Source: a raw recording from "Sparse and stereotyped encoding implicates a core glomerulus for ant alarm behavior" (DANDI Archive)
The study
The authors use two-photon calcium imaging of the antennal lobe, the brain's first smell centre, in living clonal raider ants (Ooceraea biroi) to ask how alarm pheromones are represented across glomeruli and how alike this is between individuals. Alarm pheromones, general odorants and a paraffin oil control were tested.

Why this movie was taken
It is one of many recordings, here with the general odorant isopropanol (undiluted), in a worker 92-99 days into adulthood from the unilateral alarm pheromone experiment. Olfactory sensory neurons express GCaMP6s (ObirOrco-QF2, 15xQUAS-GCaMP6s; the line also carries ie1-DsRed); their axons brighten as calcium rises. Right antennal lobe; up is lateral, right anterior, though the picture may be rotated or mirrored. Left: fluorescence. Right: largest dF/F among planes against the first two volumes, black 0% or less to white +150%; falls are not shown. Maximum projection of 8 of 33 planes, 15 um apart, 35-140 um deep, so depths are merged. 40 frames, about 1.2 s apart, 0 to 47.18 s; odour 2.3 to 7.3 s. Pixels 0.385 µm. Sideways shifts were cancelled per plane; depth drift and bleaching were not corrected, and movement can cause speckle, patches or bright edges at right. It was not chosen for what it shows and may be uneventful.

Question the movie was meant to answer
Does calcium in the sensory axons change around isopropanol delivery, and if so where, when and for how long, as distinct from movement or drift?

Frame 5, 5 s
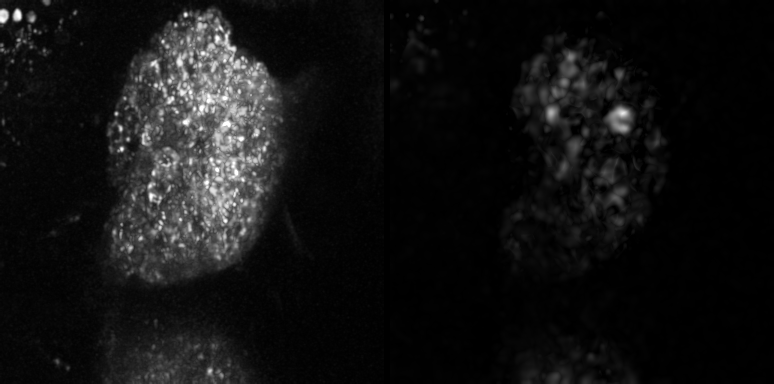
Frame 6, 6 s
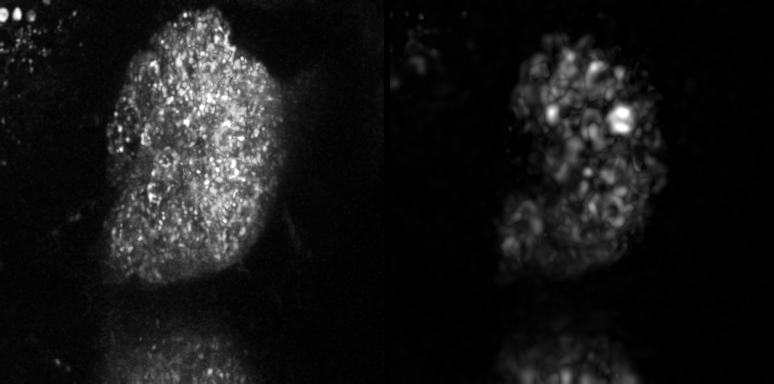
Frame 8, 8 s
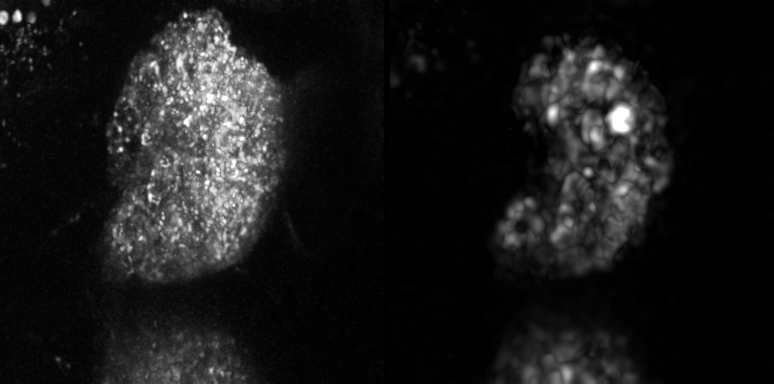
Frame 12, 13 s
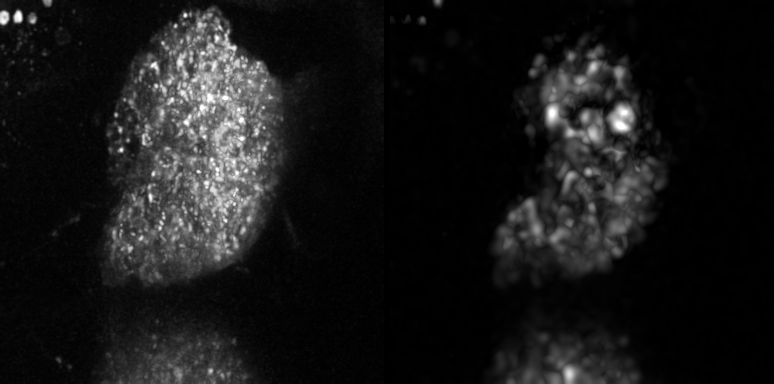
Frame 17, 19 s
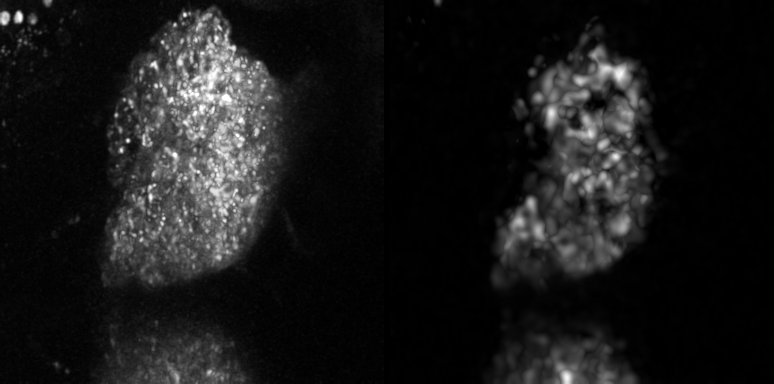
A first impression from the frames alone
Near-simultaneous, mostly weak calcium rise across much of the lobe in an old ant, under two strong sites. In the frames, the lobe is nearly dark at 3.6 s (frame 4). By 4.8 s it shows faint rings, arcs and patches over much of its area, and these strengthen to about 8 s together with the tissue medial to it. The notes measured the lobe average rising to 11% at 4.8 s and 30% at 8 s, against at most about 3% in two alarm-pheromone recordings from this ant. From other work cited in the notes, concentrated isopropanol did this in young ants but not in ants of about 60 days, so a 92-99 day ant is unexpected. Guesses: undiluted vapour recruits many low-affinity receptors, or acts on the axons less specifically than through odorant receptors. The display takes the largest dF/F among planes and hides falls, so it exaggerates breadth.

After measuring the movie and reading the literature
Undiluted isopropanol brightens most of one ant's smell centre
In one recording of one three-month-old ant, undiluted isopropanol was followed by brighter calcium-sensor signal across most of the imaged smell centre, but two other ants of similar age showed a weak, patchy rise or mostly a fall.

What cannot be tested comes first. There is one trial in this ant, no solvent control, no calcium-insensitive channel, and only a projection of eight planes, so axial movement cannot be corrected. A clear broad rise appears in 1 of 3 old-ant isopropanol movies.

In that movie isopropanol was delivered from 2.3 to 7.3 s. The display's lobe mean rose from 0.5% at 3.6 s to 11.7% at 4.8 s and 31% at frame 8. Because this display hides falls and takes the largest plane, I measured the signed fluorescence panel: +17% to +26% depending on which baseline frames are used. In frames 6-8, 106 of 119 blocks exceeded every pre-rise frame. With six strong sites masked, the remaining 88% of the lobe still rose 21%. Tissue medial to a dark gap rose 48%; that it is the opposite lobe is a guess.

Calcium is the best reading, not a proven one. Lateral shifts are small. The early pattern appears at once and fades, whereas a late pattern grows slowly and explains 2% of spatial variance at frame 5 and 14% at frame 8. By frame 26 it explains 72%, so late amplitudes are mixed with drift. Structures outside the lobe changed by 17% at frame 4, when the lobe had not brightened, showing movement that did not by itself brighten the lobe. Texture does degrade during the rise. Blur from strong sites probably adds breadth: the rise falls from 47% within them to 18% at 15-23 um.

Comparison movies narrow the claim. The two pheromone trials of this ant had 3 of 109 and 7 of 120 blocks up. The two other isopropanol ants had 60 of 130 and 3 of 121 up, the latter mostly falling. A shaky 3-hexanone movie from a 60-day ant had 59 of 110 up. Stimulus-timed falls in the same ant's 6-methyl-5-hepten-2-one movie and in the non-responding ant show that lobe-wide steps of unknown cause occur.

The same laboratory has already reported very broad responses to 48% isopropanol in young but not two-month-old ants (PMC11265976). Here the ant is older and the odour undiluted, so 'unexpected for age' is weak: dose is confounded, and 2 of 3 old ants lack a clear broad rise, in line with that paper. Recruitment of many weakly sensitive receptors is the ordinary explanation; solvent action or coupling among sensory neurons is not excluded, and none was tested. The source paper could not be opened. Full-plane registration, paraffin oil, repeats and a dilution series at known ages would decide.

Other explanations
1. Axial movement as main cause, about 12%. For: texture change; outside structures +17% at frame 4 and +11% at frame 5; in the same ant's 6-methyl-5-hepten-2-one movie a texture change and a fall occur at frame 5, with 64% of pixels below -2 SD. Against: lateral shift 0.4 px or less; rise several times larger than that fall and opposite in sign; almost no pixels falling; little spatial overlap with late drift. Not excluded without single planes.
2. Projection and display, about 5% as main cause. R takes the largest of eight planes and hides falls, so it inflates size (31% against 20% signed). The left panel is also a maximum projection with dim planes boosted up to 5-fold, so it can merge depths and overstate how much of the lobe's area responds; it cannot create the rise from a flat signal. Axial movement could.
3. Blur or scatter from strong sites, about 8% as main cause. For: rise declines with distance, 47% within sites, 22% at 6-10 um, 18% at 15-23 um and 9% in the farthest 163 pixels; dark gap +27.5%. Against: a plateau of about 18% across 10-23 um, rings and patches, 106 of 119 blocks. Likely contributes to breadth.
4. Less specific solvent action, electrical coupling within sensilla (PMC11265976 raises coupling among ant sensory neurons), or presynaptic modulation. Compatible with a real calcium rise; about 20%, not distinguished.
5. Air pulse or humidity: pheromone pulses in this ant give no broad rise in 2 of 2; under 3%, though solvent trial missing.
These overlap and are not exclusive. Different delivery or preparation quality could explain differences between ants.

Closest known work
Nearest, opened: PMC11265976. Same species, line, lobe and method. It reports that high concentration (48%) 3-hexanone and isopropanol 'frequently generated very broad responses across large portions of the AL in young but not old ants', with a >57-fold mean decline for isopropanol (young 15-20 d, old 60-61 d). Its text points to Figures S3 and S4, not viewable. Left as new: one 92-99 d ant, undiluted odour, broad rise; age and dose both differ.
PMC2841603 (opened): Camponotus fellah, 11 aliphatic odours, particular glomerular clusters in second-order neurons; no lobe-wide response in the passages read.
PMC5960692 (opened): Drosophila sensory axons show calcium changes outlasting the odour with a changed pattern; relevant to the tail, not breadth.
PMC13733831 (abstract only): synchronous spontaneous events in late pupal ant sensory neurons; not odour-evoked in adults.
PMC11166451 (not opened, abstract): fly larva, receptors and odour valence across concentrations.

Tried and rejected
Rejected as sole cause: hidden falls (signed panel); a few strong sites (masking; top 10% of blocks hold 21% of summed R); global gain; lateral movement (0.4 px or less); late drift pattern (2% of variance at frame 5).
Inconclusive: bright corner structures as a calcium-insensitive reference, since their identity is unknown and they move. I had first assigned their +17% change to frame 5; it is frame 4. Axial movement was not directly measurable. Block onset in the 3-hexanone movie was unusable because baseline movement crossed threshold. Age and dose could not be separated.

